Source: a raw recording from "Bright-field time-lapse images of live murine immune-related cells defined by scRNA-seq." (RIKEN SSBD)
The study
The depositors filmed single live mouse cells in bright field, then isolated each with an automated cell picker and profiled it by single-cell RNA sequencing, which gave its type. One set covers three cell lines (T cell, leukemia, hematopoietic progenitor); the other covers primary peripheral blood mononuclear cells (CD4+ T, CD8+ T and B cells).

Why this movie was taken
It is one of many recordings pairing a cell's live appearance with its sequenced type; it was not chosen for any event and may be uneventful. It shows one primary CD4+ T cell. Single greyscale panel, one focal plane, Nikon Ti2-E inverted microscope, 20x objective. There is no fluorescent marker; brightness is optical contrast and depends on focus. 30 frames, 1 min apart, 0 to 29 min. The field is a 32 x 32 µm crop, enlarged 4x from 100 x 100 pixels (0.08 µm per pixel as shown), so fine detail is limited. The crop appears re-centred on the cell in each frame (inferred), so travel cannot be read. No treatment or control is recorded; medium, temperature and substrate are unknown.

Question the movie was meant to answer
What do the outline, size and internal texture of a live CD4+ T cell look like over half an hour, and do they change?

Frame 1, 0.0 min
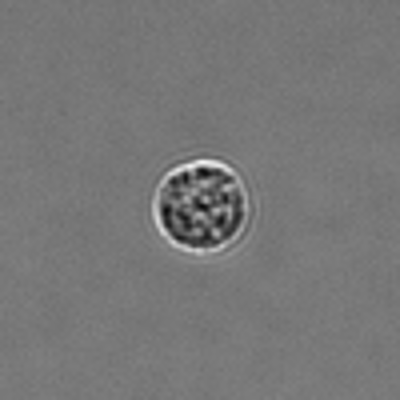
This primary mouse CD4+ T cell is rounded and apparently unpolarised, with no leading edge or trailing uropod. It spans about 7.5 µm to the outside of its bright rim, the size expected of a small, unactivated lymphocyte rather than an enlarged blast, although size alone cannot establish its activation state.

In resting T cells generally, a nucleus with condensed chromatin fills most of the volume, leaving a thin shell of cytoplasm with a few mitochondria and other organelles. Beneath the membrane, a contractile actin cortex, tied to the membrane by ERM proteins, keeps the cell round and supports short microvilli. Chemokine or antigen-receptor signals can loosen and reorganise that cortex, so the cell polarises and crawls or spreads.

Here the continuous, nearly circular margin, only slightly flattened on one shoulder, suggests an intact membrane under even cortical tension, with no obvious blebs. The coarse mottling inside probably combines chromatin clumps with overlying organelles and surface folds; without a label or a visible nuclear boundary, they cannot be separated, and focus also shapes the pattern.

No neighbour or stimulus is evident. The next half hour will test whether the cell holds this shape, volume and texture, or polarises, swells or blebs.

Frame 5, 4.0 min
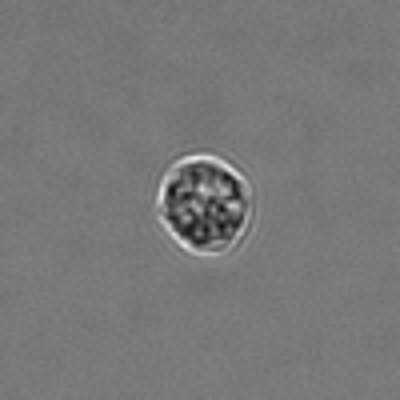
The T cell has begun to deform, so its cortex no longer looks evenly tensed as it did at the start. It stays nearly round for the first minute. A small nub appears on one flank at 2 min, and by 3 min that side has become a broad, shallow bulge beside a flattened stretch of margin. By 4 min the bulge has subsided and the outline is angular and slightly elongated, with a small notch opposite the former bulge and a thin pale crescent inside the rim at one end.

Shape change within a minute suits local actin assembly and myosin contraction, or cytoplasm pushed into a weakened patch of cortex. The crescent may be organelle-poor cytoplasm in a small protrusion, but focus could also produce it. Because the deformation has not held one site, this is restlessness rather than established polarity. The interior mottling rearranges each minute; rolling of the cell could explain this and part of the outline change. Overall size is little altered, arguing against marked swelling.

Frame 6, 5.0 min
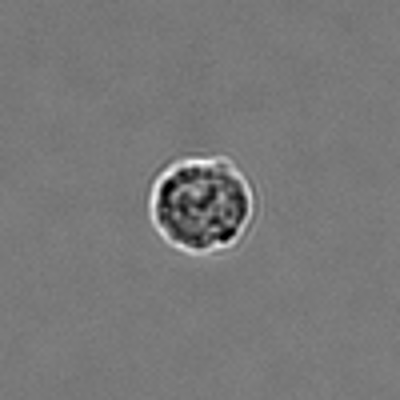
The T cell has relaxed its angular, slightly elongated shape within a minute and is nearly round again, so that deformation was not the start of stable polarity. The old notch and the pale crescent are gone. The cortex is still uneven, though: a new nub about 1.5 µm wide and paler than the cell body rises from one shoulder, and a shallow dent marks the margin more than a third of a turn away.

The nub could be a small bleb, where membrane lifts off weakened cortex and cytosol flows in ahead of the organelles, or a short actin-driven ruffle. One frame cannot separate them; in other cells, blebs typically expand within about 10–30 s and retract over one to two minutes [PMC4632591]. Cortical tension elsewhere probably restored the round outline, although rolling could also present a rounder profile.

Dark material now lies mostly near the rim around a paler, patterned centre, but rotation or focus could produce this, so it is not evidence of chromatin change. Cell size is about the same.

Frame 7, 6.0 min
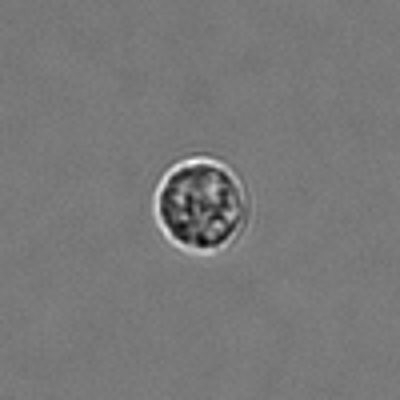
The T cell has smoothed its surface and is again almost as round as at the start, so the cortex appears to be under even tension around most of the margin. The nub and the dent are both gone within the minute. The nub thus lasted less than about two minutes, which fits a small bleb being drawn back as actin and myosin reassemble beneath the membrane. A short-lived ruffle fits as well, and rolling could have carried the nub out of profile.

The bright rim is faint along one flank, more likely because of tilt or focus there than a gap in the membrane, since the cell keeps its shape and interior contrast. The rim was also weakest on this side in most earlier frames. The small drop in apparent width is therefore not good evidence of shrinkage.

Inside, the dark band with a paler centre has given way to scattered pale patches. That fast a reshuffle suggests rotation, shifting organelles or focus rather than chromatin remodelling.

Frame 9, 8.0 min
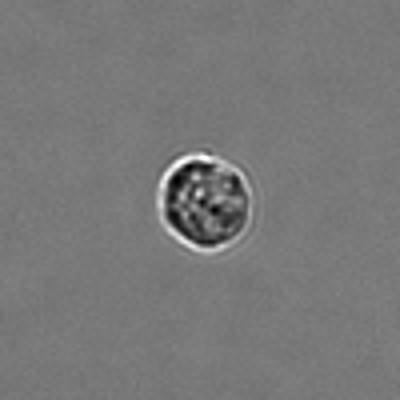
The T cell's cortex holds an even shape for about a minute and then buckles again, so its surface unrest comes in short episodes. At 7 min the cell is round, with only one shoulder slightly flattened. By 8 min that shoulder has a shallow indentation with a pale patch just inside it, and the roughly opposite margin has straightened, making the outline angular.

Local actomyosin contraction could pull the margin in, or a weak bulge could be rising beside the indentation with organelle-poor cytosol in the pale patch. A surface fold turned into profile by rolling would look similar. No protrusion extends clearly beyond the body, so there is still no sign of a leading edge.

The bright rim is complete at 7 min and the width recovers to nearly 8 µm, supporting the earlier view that the faint flank reflected tilt or focus rather than membrane damage or shrinkage. The mottling becomes finer, then coarser again, too reversibly to imply lasting nuclear change.

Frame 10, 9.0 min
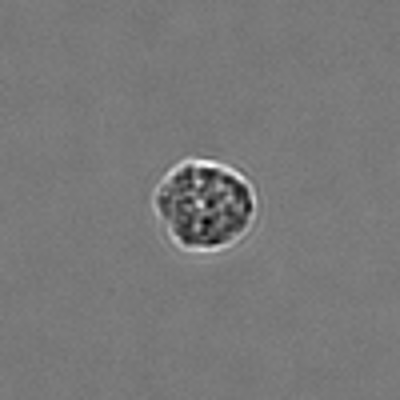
The T cell's cortical unrest has moved to another side and grown stronger. The shoulder that was indented at 8 min has smoothed out, while a flank more than a third of a turn away now pushes out as a broad bulge, about 3 µm across at its base but well under 1 µm high. A sharp notch marks one edge of the bulge, close to the stretch of margin that had straightened a minute ago. The cell is now slightly longer than wide, about 8.4 by 7.5 µm, with no clear change in overall size.

Actomyosin contraction at the notch could be squeezing cytoplasm into a neighbouring weak patch of cortex, or actin assembly could be pushing that patch outward. The bulge is somewhat paler than most of the body but mottled, so it may already hold organelles, unlike a fresh, clear bleb; overlying surface folds could look similar. Rolling could also have brought an existing fold into profile.

This is the cell's clearest asymmetry since 4 min, but only persistence at this site would suggest polarisation. The finer mottling again fits rotation or focus.

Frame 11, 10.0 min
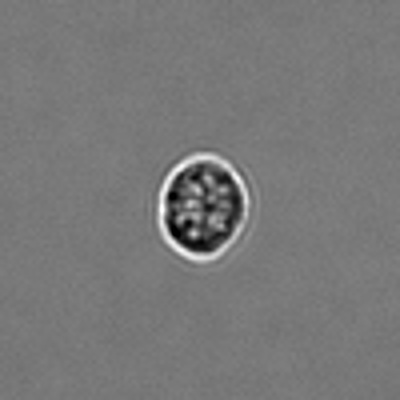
The T cell has lost the bulge and notch within a minute and become a smooth oval, so that asymmetry did not persist as polarity. The oval is about 8.5 by 7.2 µm, the most elongated outline so far, and its long axis lies roughly at right angles to the direction of the bulge. The projected area is almost the same, so the cell appears to have changed shape without clearly changing volume.

Actomyosin tension could have drawn the bulge in while cytoplasm was displaced toward both ends. Rolling could equally have turned an already oval cell to a new profile. Both ends are blunt and similar, with one straightened flank near one of them, so neither end looks like a leading edge or a uropod.

The thicker rim and coarser pale patches within a dark periphery suggest a change in focal height, which may also hide small surface folds; they are not evidence of chromatin change.

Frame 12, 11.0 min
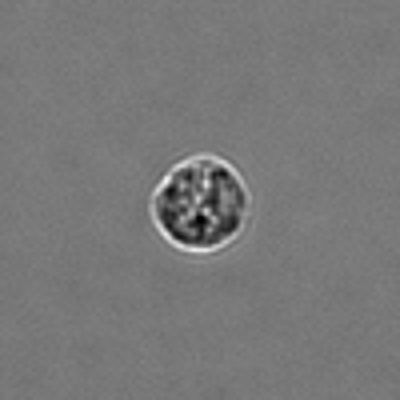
The T cell has lost its oval within a minute and is even slightly longer across the old axis, so the elongation at 10 min was another passing shape and not the start of a polarised axis. The former long axis has shortened from about 8.5 to 7.8 µm while the former short axis has grown from about 7.2 to 8.1 µm, an overshoot rather than a simple return to a circle. Projected area is almost unchanged, giving no sign of swelling or shrinkage.

Cortical tension probably pulled the blunt ends in and pushed cytoplasm toward the flanks, although an oval cell rolling to a rounder profile would look the same. The cortex is not yet even: one shoulder is flattened and meets the neighbouring flank at a blunt corner, with a small bright spot on the rim that could be a surface fold. This is too slight to be called a leading edge.

The rim is thinner and the mottling finer again, which fits a focal shift or rotation better than chromatin change.

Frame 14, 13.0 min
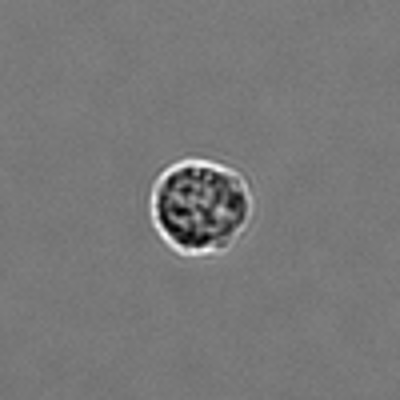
The T cell first completes a swing of its shape and then gives way at two places on one side. At 12 min it is again a smooth oval, about 8.3 by 7.3 µm and blunt at both ends, but with its long axis at right angles to the oval of two minutes before. No fixed axis of polarity would turn so far so fast; cortical tension shifting between directions, or an oval cell rolling, explains it better.

By 13 min the cell is rounder, but a pale nub about 1.4 µm wide protrudes beyond the dark body, and a second pale, slightly angular corner has formed at the shoulder roughly a quarter-turn away. The margin between them is fairly straight. The nub's paleness suggests cytosol with few organelles, as in a small bleb filling where membrane has detached from weakened cortex; a short actin ruffle or a fold rolled into profile remains possible. Two sites at once could mean the cortex is softer across that whole side, a conceivable first step toward polarity, but the earlier nub was gone within a minute, so persistence is the test.

Overall size is about the same, and the dark periphery and changed mottling still give no evidence of nuclear remodelling.

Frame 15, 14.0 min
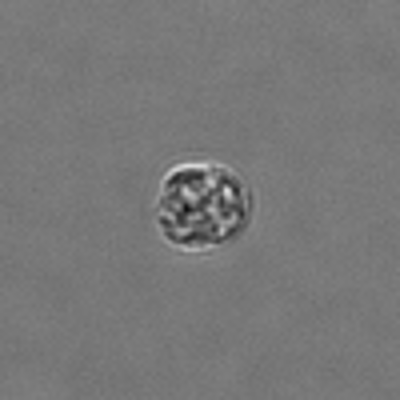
The T cell has not kept either of the protrusions on its soft side. The pale nub is gone and the angular shoulder has rounded off within the minute, leaving only a pale break in the rim beside it, so this two-site episode did not build into polarity. As with the earlier nub, reassembly of actin and myosin under the membrane could have drawn both sites in, but rolling could have carried them out of profile.

That side may not be fully settled. Between the two former sites, the smoothly curved margin carries a thin crescent just outside the mottled body. This could be a shallow cap of organelle-poor cytoplasm left as the protrusions subsided, or only a diffraction fringe.

The rim has dimmed around most of the cell to less than half its previous strength, and is nearly lost on the opposite flank, while the interior has become paler overall though still as coarsely mottled. A change in focal height or tilt explains this more simply than membrane damage, and makes the apparent fall in mean diameter, from about 8.0 to 7.6 µm, poor evidence of shrinkage. The scattered bright patches inside likewise say nothing firm about organelles or chromatin.

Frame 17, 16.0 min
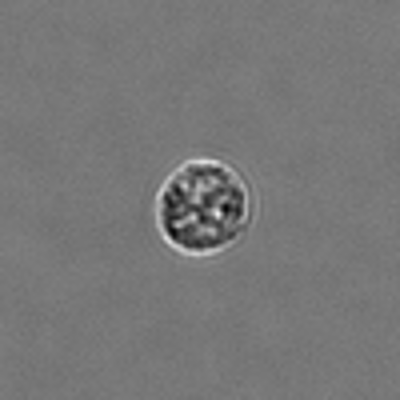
The T cell's cortex loosens and settles again within two minutes, so it still shows no stable polarity. At 15 min the body narrows to a blunt end. On a neighbouring flank, a low bulge forms around a pale patch, with a thin dark band outside it. Weakened cortex may have let organelle-poor cytosol collect there, as in a small bleb, while contraction reshaped the rest; a surface fold rolling into profile would look similar.

By 16 min the blunt end and bulge are mostly gone and the cell is nearly round, about 7.9 by 7.5 µm. One shoulder remains straight, and a small notch interrupts the margin where the bulge stood. This may be an incompletely retracted bleb or a fold. It lies on the same side as the thin crescent seen at 14 min, hinting at a softer stretch of cortex. But the rim has been weakest toward this side in most frames, smooth ones included, so optics may make small features show up there, and rolling prevents confident tracking of one site.

The rim has partly recovered around most of the cell, supporting focus or tilt, not membrane damage or shrinkage, as the cause of its earlier dimming.

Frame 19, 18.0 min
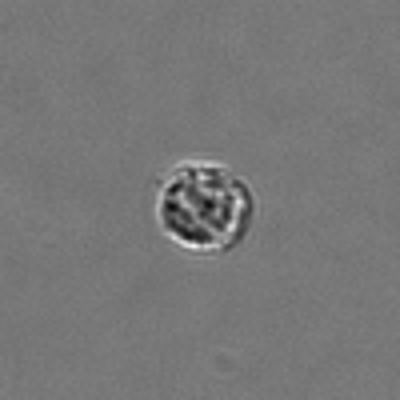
The T cell appears to be pushing out a broad cap of cytoplasm along one flank, its most extensive local change so far. At 17 min the body is almost round, but that flank loses its crisp rim and becomes ragged, with small dark bumps where the notch stood. By 18 min a dark crescent, roughly 6 µm long and about 1 µm deep, lies there outside a bright curved line, with a notch at one end.

The line may mark the edge of the main body. Measured across the cap, the whole cell is about 8 µm wide, little more than before, while the part inside the line is only about 7 µm. Most of the crescent therefore lies within the former outline. That fits a wide, shallow bleb or an actin-driven ruffle filling as the body draws back, but it fits equally well a fold or tilted edge crossing an outline that has hardly changed.

This is the side that bulged at 15 min and stayed notched at 16 min, which is compatible with a persistently soft cortex there. It could precede polarity, but the cap must last to show that. Overall size has not clearly changed, and the new oblique pale bands inside may be surface folds or shifted organelles.

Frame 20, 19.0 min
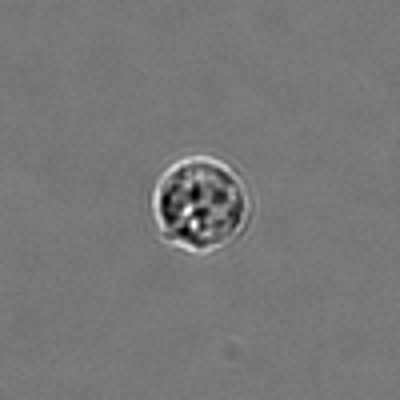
The T cell has lost the broad cap within a minute and rounded up, so even its most extensive deformation did not become a leading edge. The flank that carried it is again a smooth curve, with the mottled body reaching close to the rim. Cortical actin and myosin may have reassembled under a wide bleb and drawn it in, but a cap or fold rolling out of profile fits equally well.

The cortex is still uneven elsewhere. More than a third of a turn from the former cap, a small grey nub about 1 µm wide sits beside a shallow dent, perhaps a new bleb with little organelle content or a fold. Activity there weakens the idea of one persistently soft side, unless the cell has rotated.

Two bright spots inside, near the nub, could be refractile vesicles or folds seen from above; focus may exaggerate them. The cell measures about 7.8 by 7.6 µm, so there is no sign of swelling or shrinkage.

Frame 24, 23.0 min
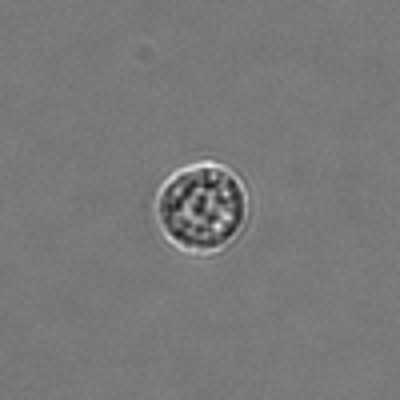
The T cell's cortex goes through another brief episode of unrest and settles by 22 min, still without polarising. At 20 min the nub and dent have gone, but a curved pale line with a dark crescent outside it appears on the other flank, apparently where the cap stood at 18 min. This recurrence partly revives the idea of a softer stretch of cortex there. A shallow bleb could be refilling, or a surface fold could be rolling back into profile.

At 21 min the crescent is gone and the outline is angular, with a blunt corner between straightened flanks, suggesting uneven actomyosin tension. That corner smooths away within a minute, leaving an almost circular cell about 7.6 µm across. At 23 min only one slightly flattened shoulder and a faint corner remain, with no clear change in size.

The paired bright spots seen at 19 min do not persist. Others come and go, fitting folds or organelles moving through focus better than fixed structures.

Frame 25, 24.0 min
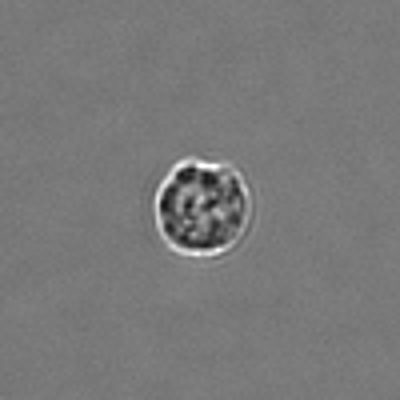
The T cell's cortex buckles again after its brief calm, at the slightly flattened shoulder and faint corner left at 23 min. Within a minute the corner has given way to a shallow dent about 1.5 µm wide. On one side of it, a low bulge has risen from the formerly flattened margin, while a pale, blunt shoulder lies on the other. The rest of the outline stays smoothly rounded.

Local actomyosin contraction could be drawing in the dent and displacing cytoplasm into the softer margins beside it. The bulge holds dark material like the body, so it may contain organelles; the pale shoulder better fits a small bleb filled with clear cytosol. A surface fold rolling into profile could produce both.

The rim is continuous and the cell measures about 7.9 by 7.6 µm, so there is no clear swelling. Nothing yet resembles a leading edge, and the coarser mottling again fits rotation or focus.

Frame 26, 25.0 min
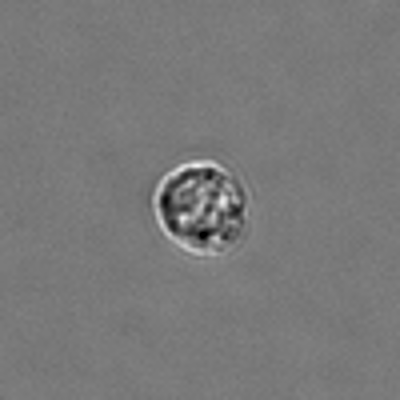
The T cell has smoothed out the dent and both neighbouring bulges within a minute, so this buckling was as short-lived as the earlier ones. The former site is now an almost even curve, probably because cortical tension recovered, though rolling could have turned the dent out of profile.

The flank more than a third of a turn away has become less orderly. Its bright rim fades, and small dark and pale patches reach the margin, giving it a ragged look over about 2 µm. The cell may be ruffling there or beginning a shallow bleb that already contains organelles. The flank looked similarly ragged at 17 min, just before the broad cap appeared, but tilt or focus could also blur the rim, and no clear protrusion stands out.

The cell measures about 7.7 by 7.6 µm, with no convincing shrinkage. The brighter interior spots could be folds or refractile organelles brought into focus.

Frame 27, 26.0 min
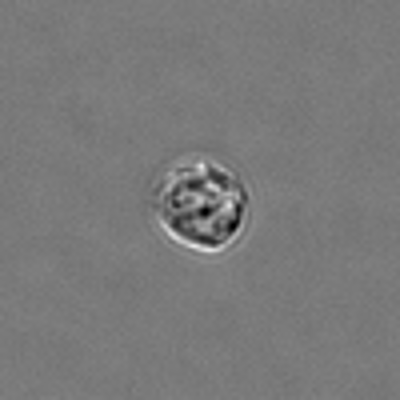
The T cell has not built a cap on the flank that looked ragged at 25 min. That margin is now crisp, meeting a straightened neighbouring stretch at a blunt corner, so its resemblance to the 17 min prelude did not hold. The disorder has instead appeared on roughly the opposite side. There a thin, pale fringe, about 4 to 5 µm long and up to 1 µm deep, lies outside a broken bright line, with a bright spot at one end.

The line may mark the edge of the main body and the fringe a shallow bleb of organelle-poor cytosol over weakened cortex, perhaps driven by contraction at the straightened margin. The bright spot could be a surface fold. But one flank sharpened as the opposite one blurred, so tilting or rolling may explain much of this without any new protrusion.

The cell measures about 8.0 by 7.3 µm, with no clear volume change and still no leading edge. The coarser interior pattern fits the same reorientation.

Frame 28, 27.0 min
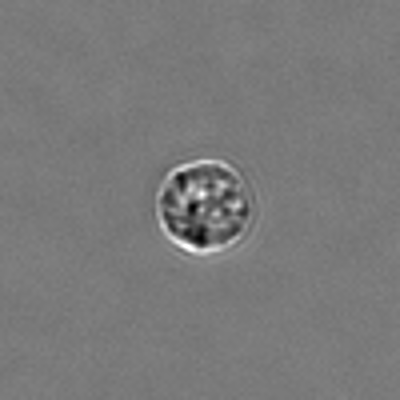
The T cell has rounded up again, and the fringe did not grow into a leading edge. Where the broken line and pale fringe lay at 26 min, a continuous, crisp margin now bounds the mottled body. Actin and myosin may have reassembled beneath a shallow bleb and drawn it in within the minute. Rolling or levelling of the cell remains at least as likely, because the whole interior pattern changed too.

The cortex is nearly, but not perfectly, even. A slightly straightened stretch remains beside the former fringe, and the blunt corner on the opposite side has softened to a faint angle, with dark material gathered just inside it.

The cell measures about 7.7 by 7.6 µm, within its earlier range, so there is no evidence of lasting volume change. The complete rim, only fainter on one flank, also argues against membrane damage at 26 min. The scattered bright and dark patches fit reoriented folds or organelles and show nothing specific about chromatin.

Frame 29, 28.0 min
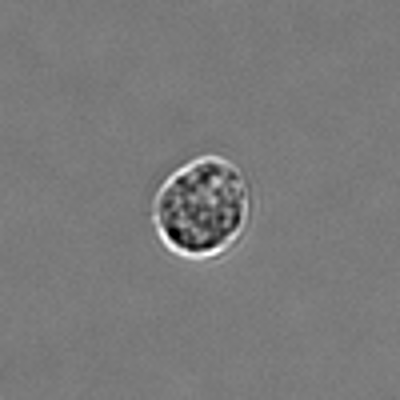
The T cell's cortex has become uneven again, drawing the near-circle of 27 min into a slightly egg-shaped outline within a minute. The slightly straightened stretch beside the former fringe has become a flat flank about 3 to 4 µm long, ending at a blunt, narrower end, while the opposite end is broad and its earlier faint angle has smoothed out.

Actomyosin contraction along the flat flank may be displacing cytoplasm toward both ends. Because the straightening builds on one already visible, real local tension is plausible, but an egg-shaped cell rolling to a new profile would look the same. The narrow end contains the same mottling as the body and carries no clear protrusion, so this is not yet polarity.

The cell measures about 8.4 by 7.4 µm, within its earlier range, giving no good evidence of swelling. The finer mottling, thicker rim and dark material inside the broad end fit reorientation or focus rather than chromatin change.

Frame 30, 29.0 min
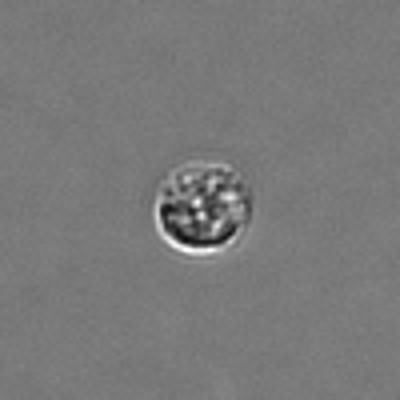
The T cell has lost its egg shape within a minute and ends the movie nearly round, about 7.7 by 7.6 µm, so the flat flank and narrow end did not become a polarised axis. Cortical tension probably drew that end in, though rolling could also hide it.

The surface is still unsettled. A pale, curved line about 5 µm across now outlines a mottled patch where the narrow end was, with a small shoulder beside it. This could be a shallow bleb or ruffle that already holds organelles, or a fold tilted into view. The rim is strong at the broad end but faint over the opposite half, which favours tilt over membrane damage. The central bright spots and dark crescent fit the same reorientation.

Over 29 min, the cell's outline changes repeatedly and reversibly. Its mean apparent diameter is about 7.8 µm up to 13 min and 7.6 µm afterwards, but the rim dims at the same point, so focus could account for this small step and shrinkage is not shown. The interior pattern keeps little of its layout from one minute to the next. Brief cortical remodelling and rolling probably both contribute; no sustained leading edge, swelling or demonstrable nuclear change appears.

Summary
This primary mouse CD4+ T cell stays small and broadly round, while its surface deforms and recovers repeatedly. In resting lymphocytes generally, a contractile actin cortex tied to the membrane by ERM proteins holds a thin cytoplasmic shell around a large nucleus [PMC7073024 for the ERM link]. Local contraction, weakened membrane attachment or actin assembly can each reshape the margin within a minute.

The cell starts smooth at 0 min. It deforms at 2–5 min, is nearly round at 6–7 min, and bulges beside a sharp notch at 9 min. A smooth oval of about 8.5 by 7.2 µm at 10 min gives way by 12 min to one of about 8.3 by 7.3 µm at right angles to it. Pale nubs at 13 min are gone by 14 min, and a broad cap at 18 min is gone by 19 min. The cell is almost circular at 22 min, dented at 24 min, egg-shaped at 28 min and nearly round again at 29 min.

These episodes fit brief cortical remodelling, probably combined with rolling. No leading edge, uropod or lasting polarity appears; a CD8+ T cell filmed in the same study was plainly elongated with a tail, so this view can show polarity when it exists.

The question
The movie answers this partly. It is clear for outline: the cell is nearly round (0, 16, 29 min) but changes reversibly, with a bulge and notch at 9 min and a dent at 24 min. Size is fairly clear: most diameters lie between 7.2 and 8.5 µm, and the 10 min oval has almost unchanged area. Mean apparent diameter steps from about 7.8 to 7.6 µm at 14 min, but the rim dims at the same moment and stays weaker on average, so focus could explain it. Height is unseen, so constant volume is only inferred.

Texture is described but not explained. The coarse mottling is nearly as different after one minute as after many, except between 6 and 7 min, when part of the layout is kept. Focus, rotation, organelles and surface folds cannot be separated. One untreated cell cannot show what is typical of CD4+ T cells.

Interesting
1. Protrusions usually vanish within one or two minutes (5–6, 13–14, 18–19 min). Blebs in other cells expand in about 10–30 s and retract over one to two minutes [PMC4632591], so blebbing with cortical repair would fit; I am moderately confident the outline changes, but not that these are blebs. The 18 min cap lies mostly within the former outline, so it could be a fold. Imaging membrane and F-actin every few seconds in 3D, with and without myosin II or ROCK inhibition, would separate blebs, ruffles and rolling.

2. One flank is repeatedly disturbed at 15–18 min and perhaps again at 20 min. A locally soft cortex, possibly an early polarity cue, is conceivable. Confidence is low: the rim is weakest toward that side in most frames, even smooth ones, which points to optics; rotation prevents tracking; and another flank deforms at 19 min. Surface fiducials with labelled phospho-ERM reporters or uropod markers could test it.

3. The interior pattern reshuffles almost every minute, and at 29 min a dark crescent lies opposite a faint rim. Turning within the image plane does not restore the pattern, so tumbling out of the plane is likely, with moderate confidence; moving organelles or a nucleus turning inside the cell are weaker possibilities. Two other rounded cells in the study, a CD4+ T cell and a B cell, also lose most of their pattern each minute, whereas a CD4+ T cell held against a neighbouring body keeps its pattern almost unchanged. That suggests free tumbling, not imaging noise. Labelling DNA, mitochondria and membrane together in z-stacks, and comparing adherent with suspended cells, would test this.

